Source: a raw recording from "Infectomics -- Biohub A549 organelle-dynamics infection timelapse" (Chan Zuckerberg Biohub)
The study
Live human lung adenocarcinoma cells (A549) carrying a fluorescent organelle reporter are filmed over time on Mantis, a label-free and light-sheet microscope, either uninfected or with Zika or dengue virus.

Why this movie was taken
It is one field of many in a systematic collection, not chosen for what it shows, and may be uneventful. Dengue virus was used at MOI 5. Top panel: fluorescence, green = G3BP1 (cytosolic; gathers in stress granules), magenta = mCherry viral infection sensor. From general knowledge, not the record, such sensors are anchored in the endoplasmic reticulum and move to the nucleus if cut by the viral protease. Bottom panel: label-free phase of the same field, one plane. 22 frames, 27.8 min apart, 5 to 14.73 h after infection (taking the archive's 'hours post perturbation' as the first frame); 0.190 µm per pixel. Fluorescence is a projection that may not span the cells' whole depth, shown with gamma 0.7 and fixed contrast; the brightest parts can saturate. Bleaching, drift and focus are uncorrected. Other fields of this well may overlap it. Uninfected fields from well B4 serve for comparison.

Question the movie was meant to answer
Do the distributions or brightness of G3BP1 and the sensor, or the cells' appearance in phase, change over these hours, and in which cells?

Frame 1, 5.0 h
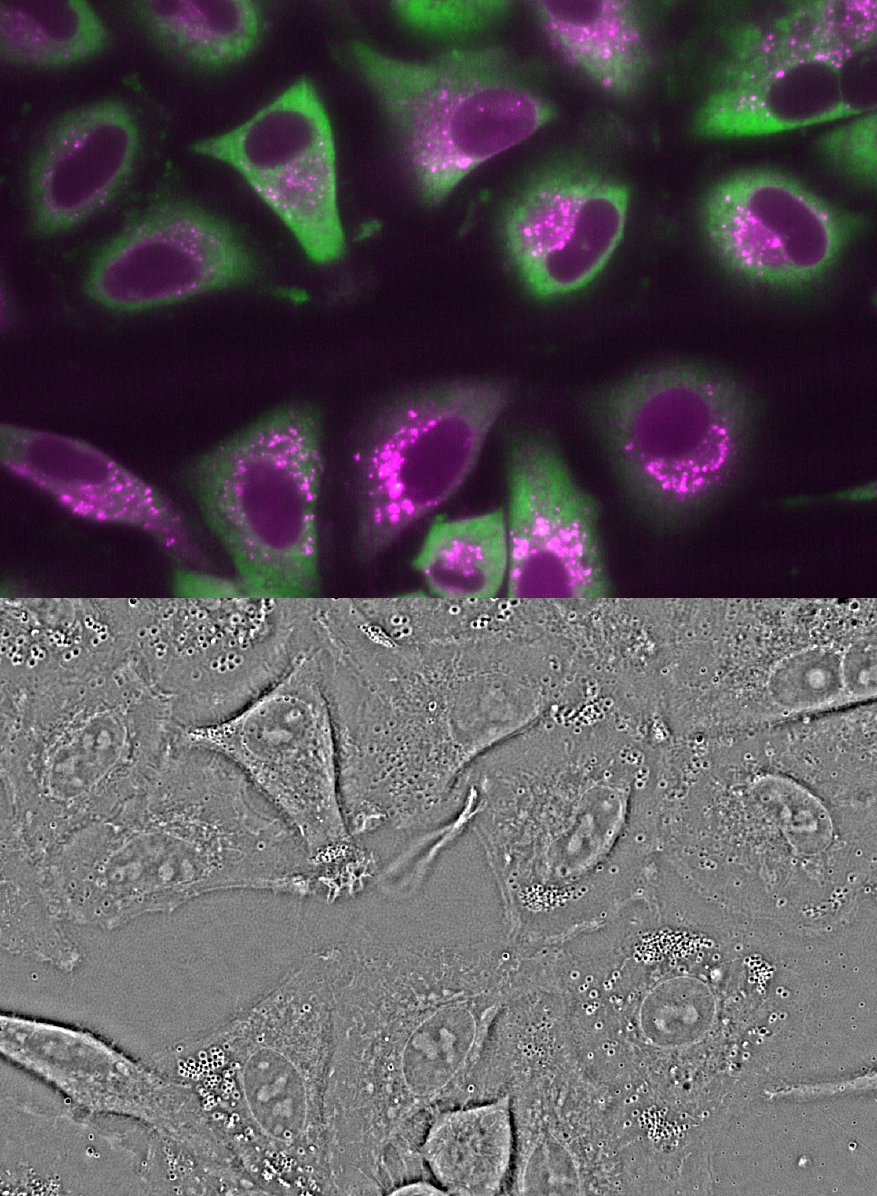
These A549 lung epithelial cells are at an early stage of dengue exposure and, on this evidence, are not mounting a stress-granule response. G3BP1 is an RNA-binding protein that normally stays dispersed in the cytosol; when translation initiation stalls, it condenses with untranslated mRNAs into granules. Here it is smooth and excluded from nuclei in every cell, at levels that vary widely between neighbours, probably reflecting reporter expression and cell thickness.

Dengue enters through endosomes, and its RNA is translated at the ER into a polyprotein that the viral NS2B-NS3 protease helps cut. If the sensor works as such reporters usually do, that protease would release mCherry to the nucleus. At 5 h most sensor signal sits in perinuclear puncta, often on one side of the nucleus, rather than in an ER-like network. These may be lysosomes, where mCherry resists degradation, or sensor aggregates. Nuclei carry only a dim, even signal, which could be baseline leakage or out-of-focus light, so it does not establish cleavage.

In phase, the cells are mostly well spread, with intact nuclear outlines, clear nucleoli and clusters of refractile droplets or vesicles, probably lipid-rich. The test is whether individual nuclei gain mCherry, and whether G3BP1 condenses, as any infection advances.

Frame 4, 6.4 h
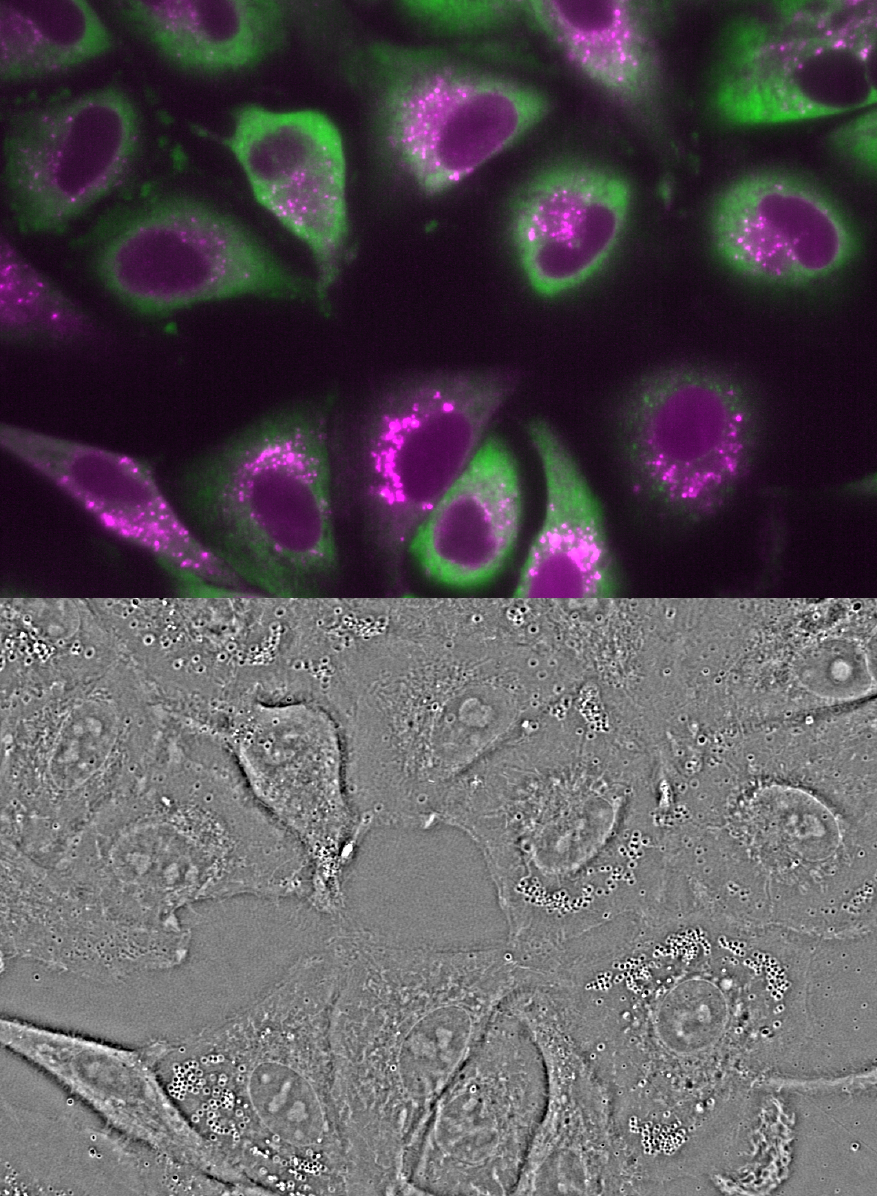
The cells are crawling and remodelling their shape while both reporters change little, so nothing here yet establishes dengue protease activity or translational arrest. The strongly G3BP1-positive triangular cell stretches a narrow process by 5.5 h, then pulls it in and is compact by 6.4 h. That looks like a protrusion-retraction cycle of actomyosin-driven motility. The small compact cell at the lower edge pushes up between its neighbours and spreads, its nucleus becoming clearer in phase, and a lamella advances into the cell-free gap from the left.

G3BP1 stays mostly diffuse through these shape changes. In the droplet-rich cell at lower right it is now faintly speckled, possibly early condensation, but droplets excluding cytosol or a focus shift could do the same. The spreading cell's nucleus shows its mCherry more plainly and has fewer bright puncta nearby, but its flattening and changing focal position could explain this. The puncta elsewhere rearrange around nuclei. Nuclear mCherry has risen by roughly a fifth to a third in the droplet-rich cell, in the pointed cell at the lower edge and in the right-hand large cell, while the left-hand nuclei stay flat; that is a selective but still small gain.

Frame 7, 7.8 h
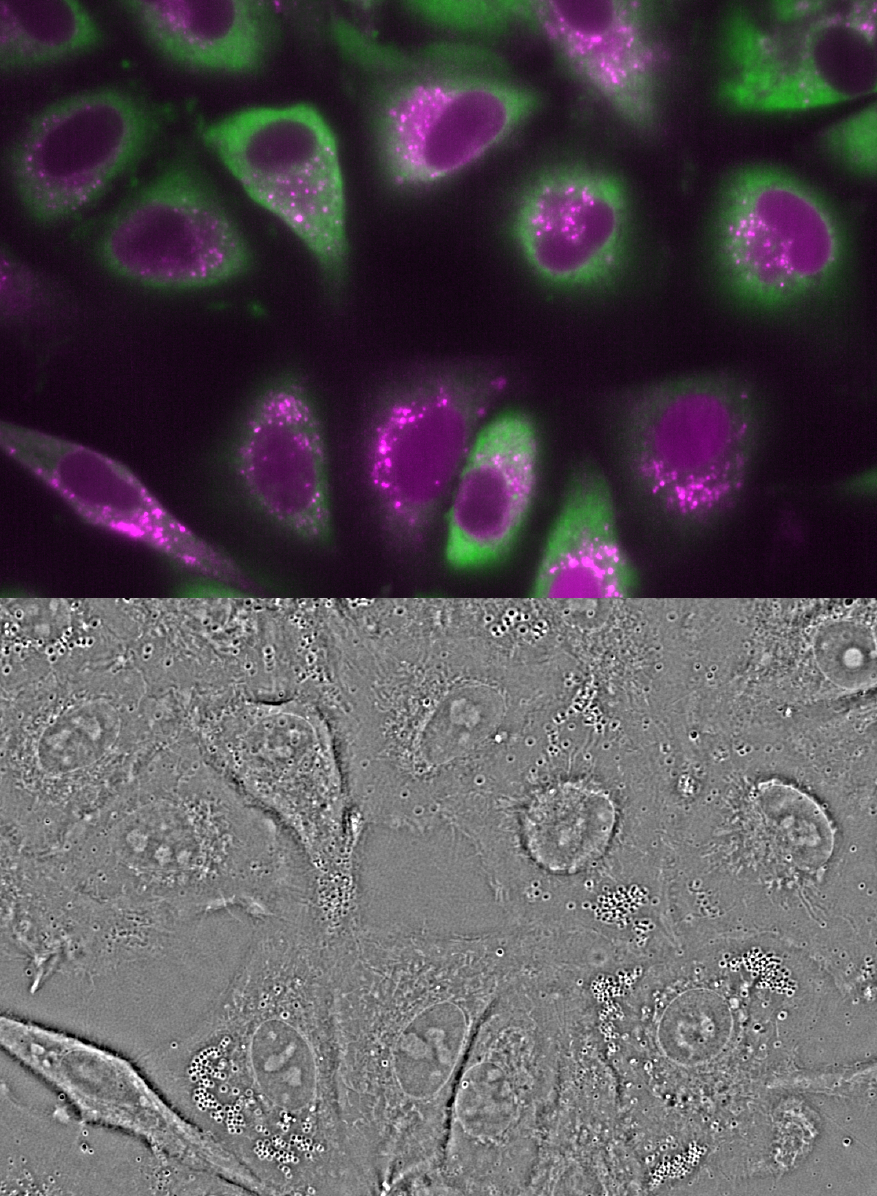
The cells keep migrating and redistributing their organelles without a stress-granule response, but some have begun to gain nuclear mCherry, the first sign compatible with sensor release. Since 5.0 h the right-hand large nucleus has nearly doubled, and the central lower and droplet-rich lower-right nuclei are up by more than half; the pointed cell at the lower edge has also about doubled, though its crowded perinuclear sensor adds glow there. The triangular and left-hand nuclei are unchanged, so a field-wide change in excitation is unlikely. With another ER-anchored reporter, dengue-driven nuclear entry began at about 8 h (PMC9640912), so the timing is plausible, but the gains are still small.

The faint G3BP1 speckles in the droplet-rich cell at lower right did not persist or grow, which weakens the idea of early condensation. Its G3BP1 signal also dims, as it does in the droplet-rich cell at lower left; thinning or a focus change could explain this better than protein loss.

The triangular cell elongates again while its tail stays anchored toward the gap, fitting repeated protrusion and contraction. The small G3BP1-rich cell narrows and slides up alongside its neighbour. mCherry puncta regroup within hours: in the lower-left droplet-rich cell a cap over the nucleus disperses around it. That suits vesicles moved along microtubules, probably lysosomes.

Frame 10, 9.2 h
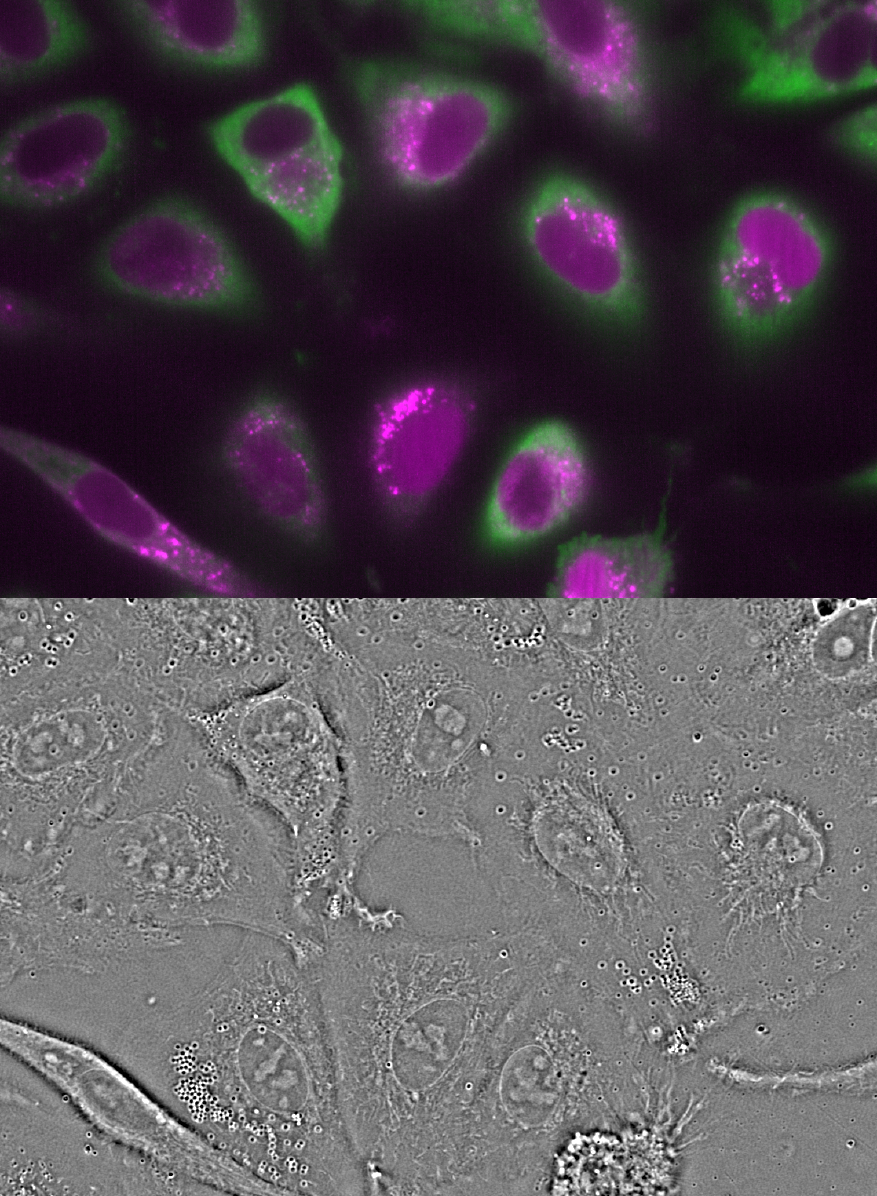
The droplet-rich cell at lower right dies or at least collapses abruptly, probably by apoptosis: spread and intact at 7.8 h, by 8.2 h it has contracted into a blebbing, ragged mass with a shrunken nucleus. Caspase-driven actomyosin contraction could detach the cortex and drive such blebbing. Its nuclear mCherry had already risen while it was still spread, and compaction adds little more. Dengue could have triggered this, but 8 h is early for virus-induced killing, and one sudden death cannot separate infection from background or light stress.

By 8.7 h fragments lie where it stood, and its remains overlap the pointed G3BP1-positive cell at the lower edge, whose sensor-bright nucleus now sits within the ragged mass. At 9.2 h that cell's process has gone and the mass is dim in G3BP1, two-lobed and granular in phase, with spiky edges and a long thin strand. The pointed cell has probably collapsed too, although debris may simply cover it.

Surviving cells keep G3BP1 diffuse. The triangular cell pulls in its tail, while the rounded central cell, the left-hand of the two large cells at right, elongates as its puncta gather beside the nucleus. Nuclear mCherry climbs by about a fifth in this cell, a third in its right-hand neighbour and half in the central lower cell, with the triangular and small G3BP1-rich nuclei flat. That continuing selective rise favours sensor cleavage, though infection is not shown directly.

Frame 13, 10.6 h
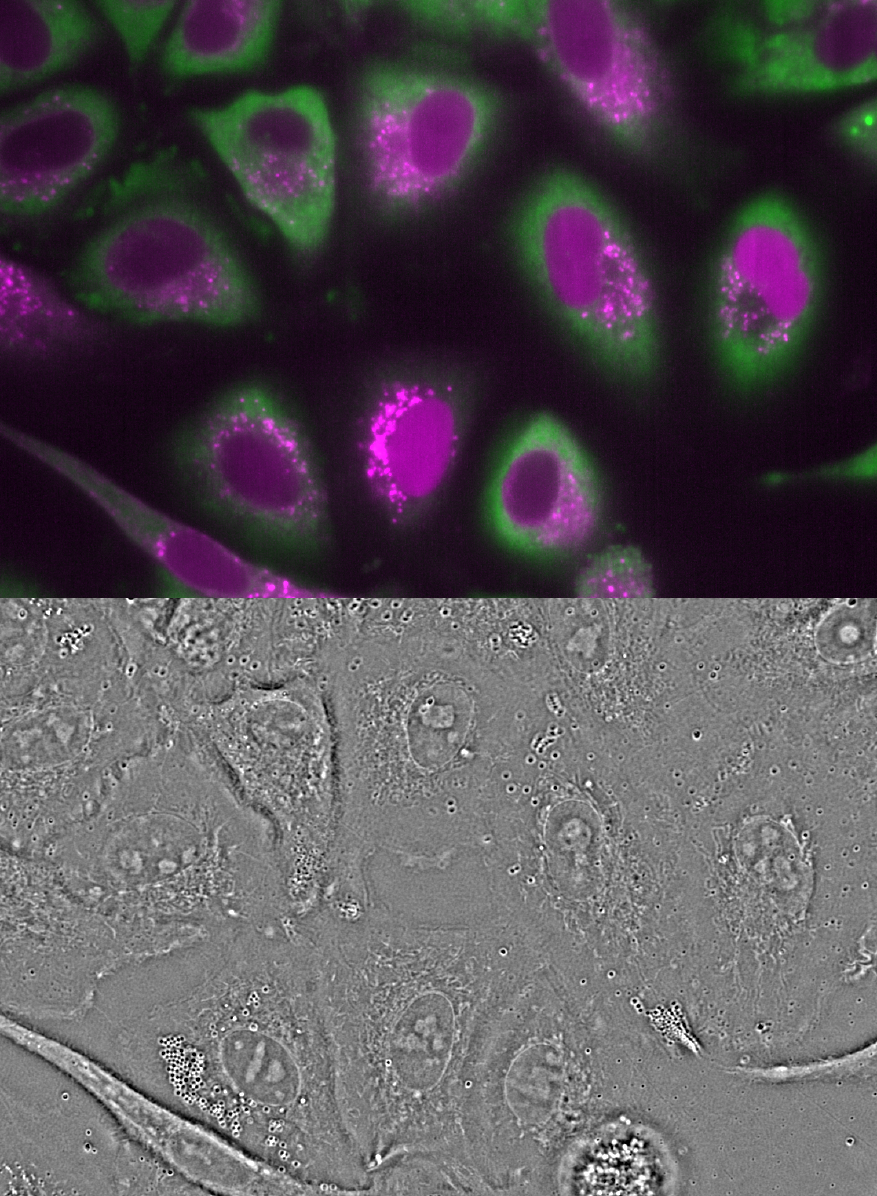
A cell at the upper edge most likely divides. It loses its clear nuclear outline by 9.6 h and its cortex blebs at 10.1 h, then by 10.6 h two smooth cells lie side by side, parted by a cleft, where one had been. Blebbing fits the relaxing cortex of mitotic exit rather than death; an uninfected cell in the same series also blebs as it splits. Some cells therefore still cycle in the virus-treated well.

G3BP1 condenses in the small cell at the right edge, above the gap: faint specks at 9.6 h brighten by 10.1 h, and two clear foci are present at 10.6 h. They are the first credible stress-granule candidates, which would imply stalled translation initiation, but protein aggregates could look similar at the edge of the field. Other cells keep G3BP1 diffuse, so there is no population-wide response.

The collapsed remains draw in their spikes and round up, in keeping with continuing death, as the bright nuclear glow passes out of view. The small G3BP1-rich cell above them stays spread and intact.

Nuclear mCherry keeps climbing in both large cells at right, the central lower cell, the upper central cell and one at the upper edge, by roughly a third to a half. The triangular and small G3BP1-rich nuclei hardly change, which strengthens the case for sensor cleavage in a subset of cells. G3BP1 recovers in several flat cells together, suggesting a focus shift.

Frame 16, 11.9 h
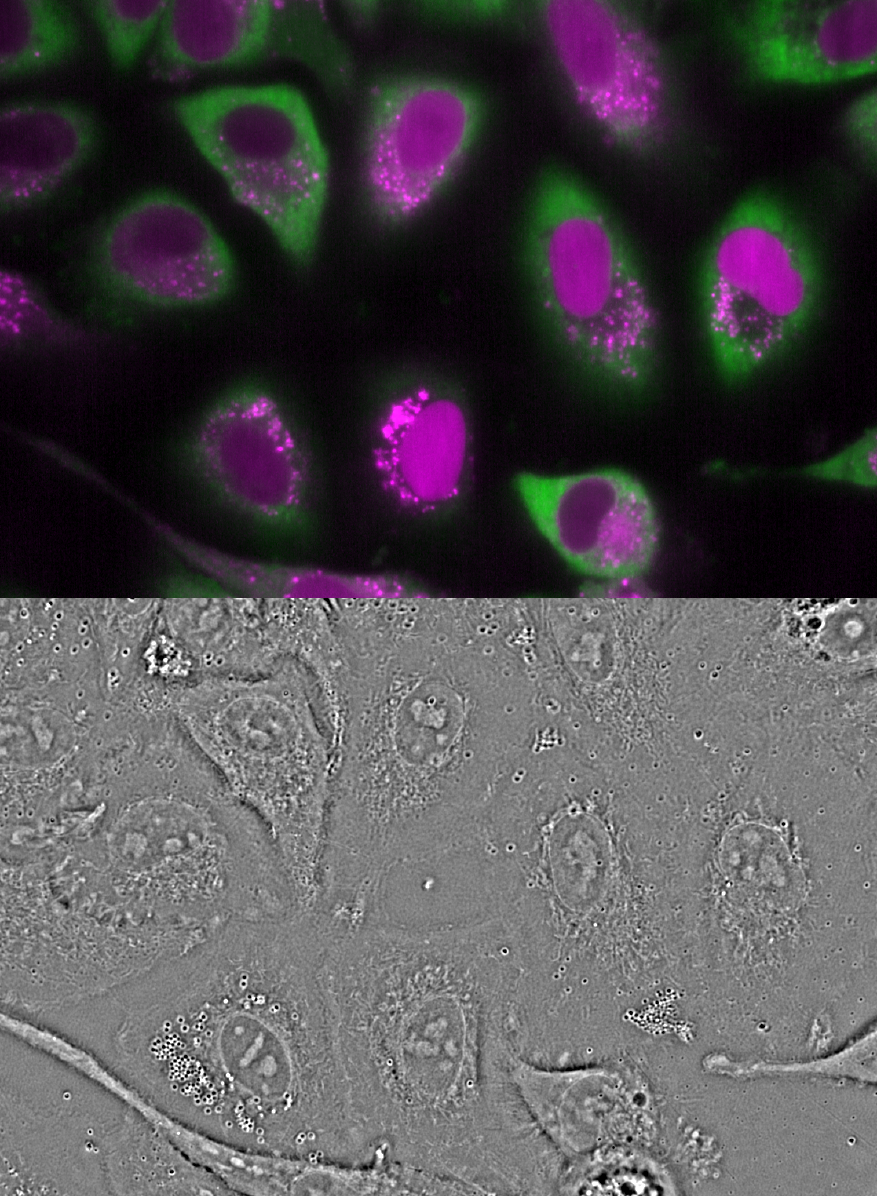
The small G3BP1-rich cell repolarises rather than dying. It pulls in and moves toward the collapsed remains by 11.0 h, then by 11.9 h draws out a pointed corner on the opposite side. A dark vacuole appears beside its sensor-rich perinuclear mass at 11.5 h, with a matching hole in the G3BP1. It may have engulfed debris, as epithelial cells can, but a swollen endosome or simple overlap with the remains is possible. The cell at the right edge withdraws its process and then re-extends it with a blunt tip.

The two G3BP1 foci at the right edge are out of view by 11.0 h, and G3BP1 in the visible corner is diffuse at 11.9 h. That weakens them as evidence of a sustained translational block, although the cell may have carried them past the field edge.

Nuclear mCherry rises by a fifth to nearly a half in the two large cells at right, the central lower and upper central cells and the one at the upper edge, while the triangular and G3BP1-rich nuclei hardly change and the lower-left nucleus gains less. The image background drops at 11.0 h, which exaggerates contrast, but the gain remains once it is subtracted, and nuclei in uninfected fields stay nearly level over the same hours. This cell-to-cell difference fits sensor cleavage, with unequal expression still able to shape how bright each nucleus becomes.

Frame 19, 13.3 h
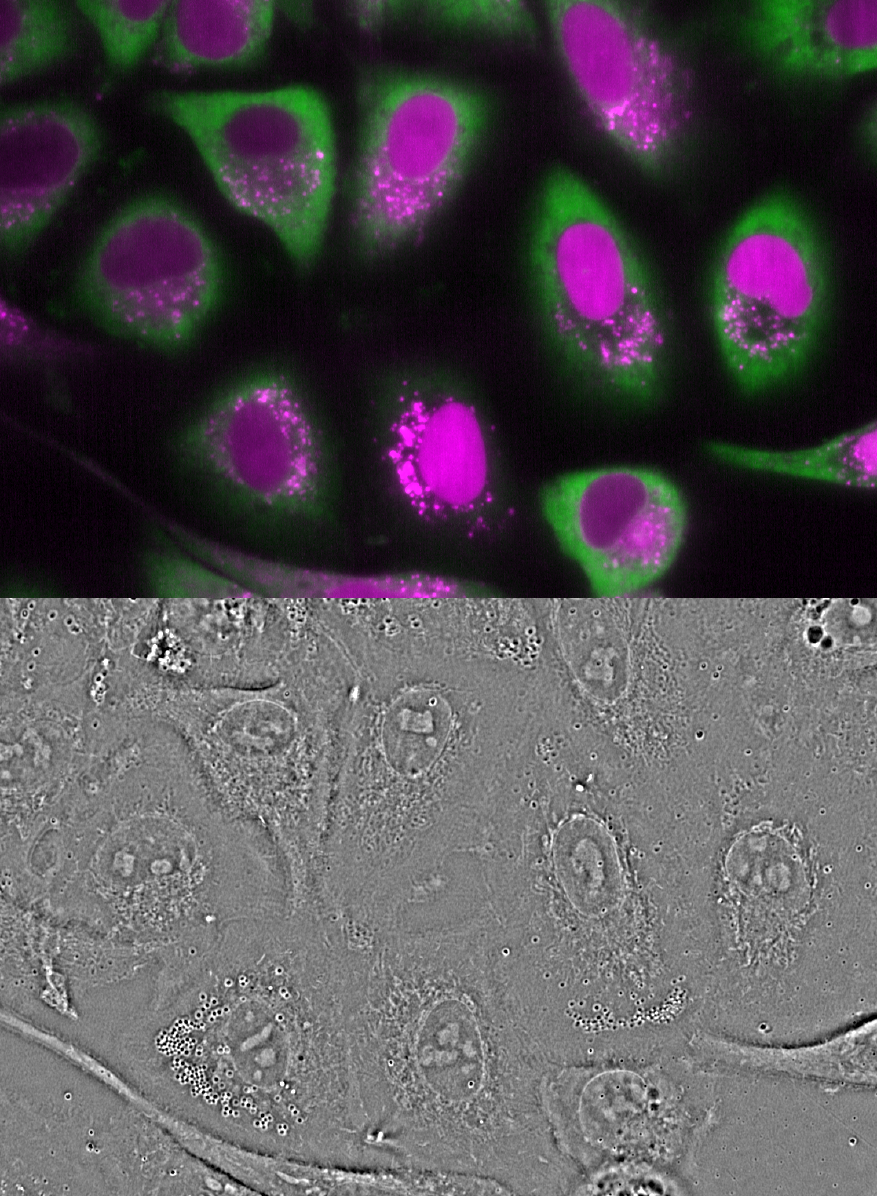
Nuclear mCherry rises across nearly all the cells in view, so the absolute gap between bright and dim nuclei widens although both classes gain by a similar proportion. The central lower nucleus and the left-hand of the two large cells at right brighten by roughly 40 to 50 percent. The triangular, left-hand, lower-left and G3BP1-rich nuclei remain far dimmer but gain by about 40 to 50 percent as well. Uninfected nuclei in the same series rise by only about a tenth over these hours, so a field-wide brightening explains just part of this. Sensor cleavage advancing in the bright cells and beginning in some dim ones is probable. The puncta do not empty as nuclei fill, so any freed mCherry probably comes from a diffuse or newly made pool.

G3BP1 stays diffuse even where nuclear mCherry is highest, so infection, if present, is not driving visible stress granules in these cells. In the cell at the upper right corner, G3BP1 turns speckled at 12.4 to 12.9 h and is smooth again at 13.3 h; brief condensation or a change of focal plane could explain this.

The G3BP1-rich cell blunts its pointed corner and extends a new tail toward the remains. The right-edge cell moves into view with a nucleus already bright in mCherry, adding another candidate. Its knobbed process becomes a broad, flattened front, consistent with renewed protrusion.

